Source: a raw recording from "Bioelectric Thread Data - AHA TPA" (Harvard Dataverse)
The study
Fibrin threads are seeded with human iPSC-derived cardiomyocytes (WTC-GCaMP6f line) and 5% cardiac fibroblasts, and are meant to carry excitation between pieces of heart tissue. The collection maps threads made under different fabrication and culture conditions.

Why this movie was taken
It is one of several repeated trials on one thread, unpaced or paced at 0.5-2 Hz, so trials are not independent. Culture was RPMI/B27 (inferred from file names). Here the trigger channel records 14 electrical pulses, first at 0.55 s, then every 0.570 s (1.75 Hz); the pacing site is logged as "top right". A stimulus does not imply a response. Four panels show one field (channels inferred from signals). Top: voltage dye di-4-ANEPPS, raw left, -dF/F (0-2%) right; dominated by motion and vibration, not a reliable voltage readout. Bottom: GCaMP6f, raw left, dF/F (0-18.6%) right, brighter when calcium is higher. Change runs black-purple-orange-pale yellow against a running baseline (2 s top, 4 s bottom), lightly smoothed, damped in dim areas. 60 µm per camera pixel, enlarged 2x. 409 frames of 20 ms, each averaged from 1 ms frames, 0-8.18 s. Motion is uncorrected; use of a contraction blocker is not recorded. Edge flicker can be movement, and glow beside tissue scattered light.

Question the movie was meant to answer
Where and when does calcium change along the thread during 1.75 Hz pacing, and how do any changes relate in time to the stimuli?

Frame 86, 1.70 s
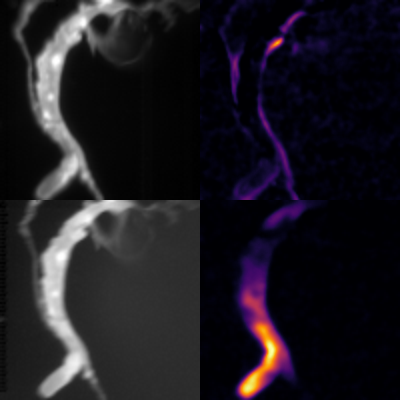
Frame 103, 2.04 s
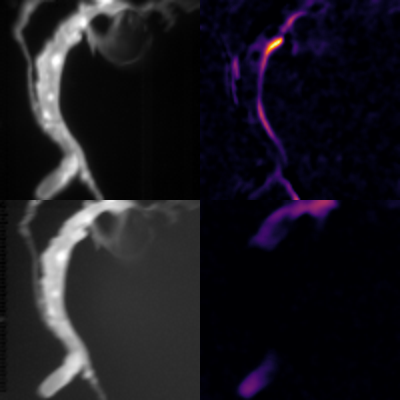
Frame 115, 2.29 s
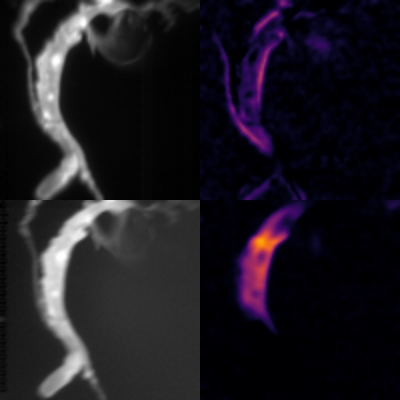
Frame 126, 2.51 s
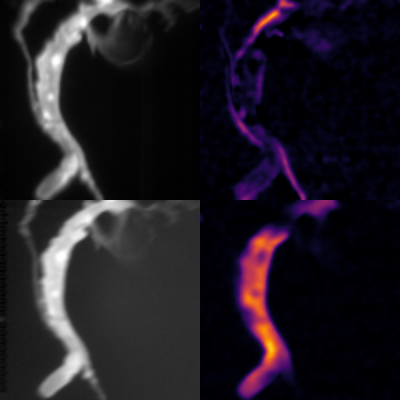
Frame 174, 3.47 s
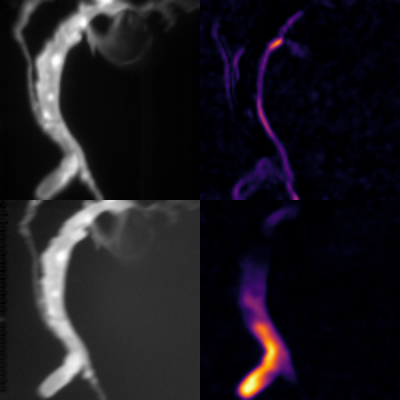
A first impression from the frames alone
Conduction switches by itself from 3:2 Wenckebach-like block to one-to-one at a constant 1.75 Hz. Seen: beats after the 1.12, 2.83 and 4.54 s pulses activate the strip but not the body. From the 5.11 s pulse onward, five consecutive beats cross, with the third-in-a-row beat entering the body at 6.88 s. Established: cardiac refractoriness can shorten over seconds of sustained rapid pacing. Inference: excitability near the shoulder accommodates during the train. An alternative not yet weighed is a process tied to the start of recording, such as warming or dye and light effects, because the repeat trial reportedly switched after a similar time.

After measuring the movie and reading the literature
Paced heart thread outgrows a repeating conduction block
In two of two recordings of one thread of human heart cells paced at 1.75 beats per second, every third beat was at first lost at one narrow stretch and then, within seconds, every beat got through; a gradual change in how fast the tissue recovers is the likely but untested cause.

What cannot be tested comes first: no movie separates time since pacing began from time since the light came on, no train exceeds 8 s, and voltage is unusable. The switch is seen; its cause is inferred, in one thread and two trials.

The thread is driven at its upper-right strip every 0.570 s and the strip follows. What changes is whether the wave passes the approach into the shoulder and body. In raw fixed-baseline calcium traces, the pulses at 1.12, 2.83 and 4.54 s excite the strip while the body only decays, with no late or small rise after 3 of 3 blocks. From the 5.11 s pulse, 5 of 5 measurable beats cross. Trial 014 has two blocks and then 8 of 8 crossings. The pattern is absent at 1.6 Hz (12 of 12 beats cross) and 0.5 Hz (4 of 4).

Before the switch each group is Wenckebach-like: about 0.19 s, about 0.3 s, then failure. Afterwards delays shorten to 0.24 s in both trials, with a plateau in 014, so this is not a longer Wenckebach cycle.

The approach to the switch looks gradual. Blocked waves reach further each time: S54, 66, 68 and S56, 70, in 3 of 3 comparisons. The second beat crosses faster without longer recovery in 3 of 5 comparisons, robustly in the main movie (81 of 81 measurement settings) and weakly in 014 (3 ms, 71 of 81). The two comparisons involving the first group fit ordinary restitution. Distal delay rises and then falls in 014; the main movie ends too early to show this.

Some results cut the other way. The first beat after each pause gets slower, not faster (185 to 194; 182 to 196 ms), so the tissue does not simply become more excitable. Calcium shortening is small. An apparently sharp recovery limit near 275 ms separates the beats in only 66 of 81 settings.

Slow adaptation of refractoriness after a recent start or change of pacing fits best, at about 65%. The strip begins unsettled in 2 of 2 trials at 1.75 Hz but steady at 1.6 Hz, where crossing delay does not drift over 7 s. Light, dye or warming, and fast restitution alone, stay possible. Averaging to 20 ms and the display baseline cannot create or hide body beats lasting hundreds of milliseconds; light scatter does blur the neck.

The record says nothing of this and no source paper was found. The nearest opened paper maps Wenckebach block in rabbit AV node (PMC10154624); short-term memory is also known (PMC5832261). What remains new is a self-resolving 3:2 block in one engineered human thread. In practice, block in the first seconds of a train need not be steady behaviour.

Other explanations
1. Light, dye or warming tied to recording start (about 13%). For: both switches fall 3-5 s after frame 1; fluorescence drifts down in the 1.6 Hz movie too. Against: at 1.6 Hz crossing delay drifts by only about 1 ms in 7 s and strip latency is flat; switch times differ by one cycle; block is present again at the start of 014 (order inferred from file numbers). The decisive test, separating light onset from pacing onset, cannot be run here, and an effect acting only near block is not excluded.

2. Purely fast restitution with coexisting rhythms, settling from the starting conditions with no slow variable (about 15%). For: 2 of 5 second-beat comparisons and the odd first group fit it; 014's remaining trend is only 3 ms; the first strip beats were disturbed. Against: the main-movie trend (81 of 81 settings), deeper penetration in 3 of 3 comparisons, and the rise and fall of body delay in 014. Coexistence may also act together with adaptation.

3. Random alternation near a critical rate (about 4%). Against: ordered drift in 2 of 2 trials and a plateau in 014. Two trials of 8 s cannot exclude later reversion.

4. Drift of stimulus or strip alone (about 2%). Against: strip latency falls only a few ms after the first beats and intervals stay near 0.57 s.

5. Display, baseline, averaging, motion or light-scatter artefact (under 1%). The raw fixed-baseline traces show the blocks, so the running baseline did not create them. Averaging 1 ms frames to 20 ms cannot remove a body beat lasting hundreds of ms; it limits timing, but control scatter is 0.6-1.7 ms across positions. Scatter blurs the neck at S50-65. The movie is the whole 8.18 s recording, but earlier pacing is unseen.

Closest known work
Nearest opened: PMC10154624 (passages), optical mapping of rabbit AV node. Same: Wenckebach periods under rapid pacing with growing delay at a localized step, then block. Differs: native heart; the passages read describe no resolution to 1:1 at constant rate.

PMC5832261 (passages opened): simulation of short-term action potential memory and its stabilizing effect after rate perturbation. Same: dependence on activation history. Differs: single non-propagated cell, no conduction block. It cites Hall 1999 and Yehia 1999 on hysteresis among 1:1 and 2:1 rhythms (not opened).

PMC13727422 (passages opened): human iPSC atrial cells with fibroblasts, conduction slowing/block after days of tachypacing. Differs: no beat-to-beat switch within a train in the passages read.

From memory, untested: rate adaptation of refractoriness over many beats is classical. Left as new: the self-resolving 3:2 block, with deepening penetration, in one engineered human thread.

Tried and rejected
A sharp recovery limit was weakened after testing: it separates blocked from crossing beats in 66 of 81 settings only. Calcium duration at an absolute 15% fall was replaced by a drift-corrected version, which leaves a small shortening. Dating pacing onset from frame 1 was rejected (beats under way at t = 0). A longer Wenckebach cycle was rejected because delays shorten in 2 of 2 trials. Amplitude in the neck is blurred by light from both sides, so wave reach was measured instead. The voltage panel was not used.

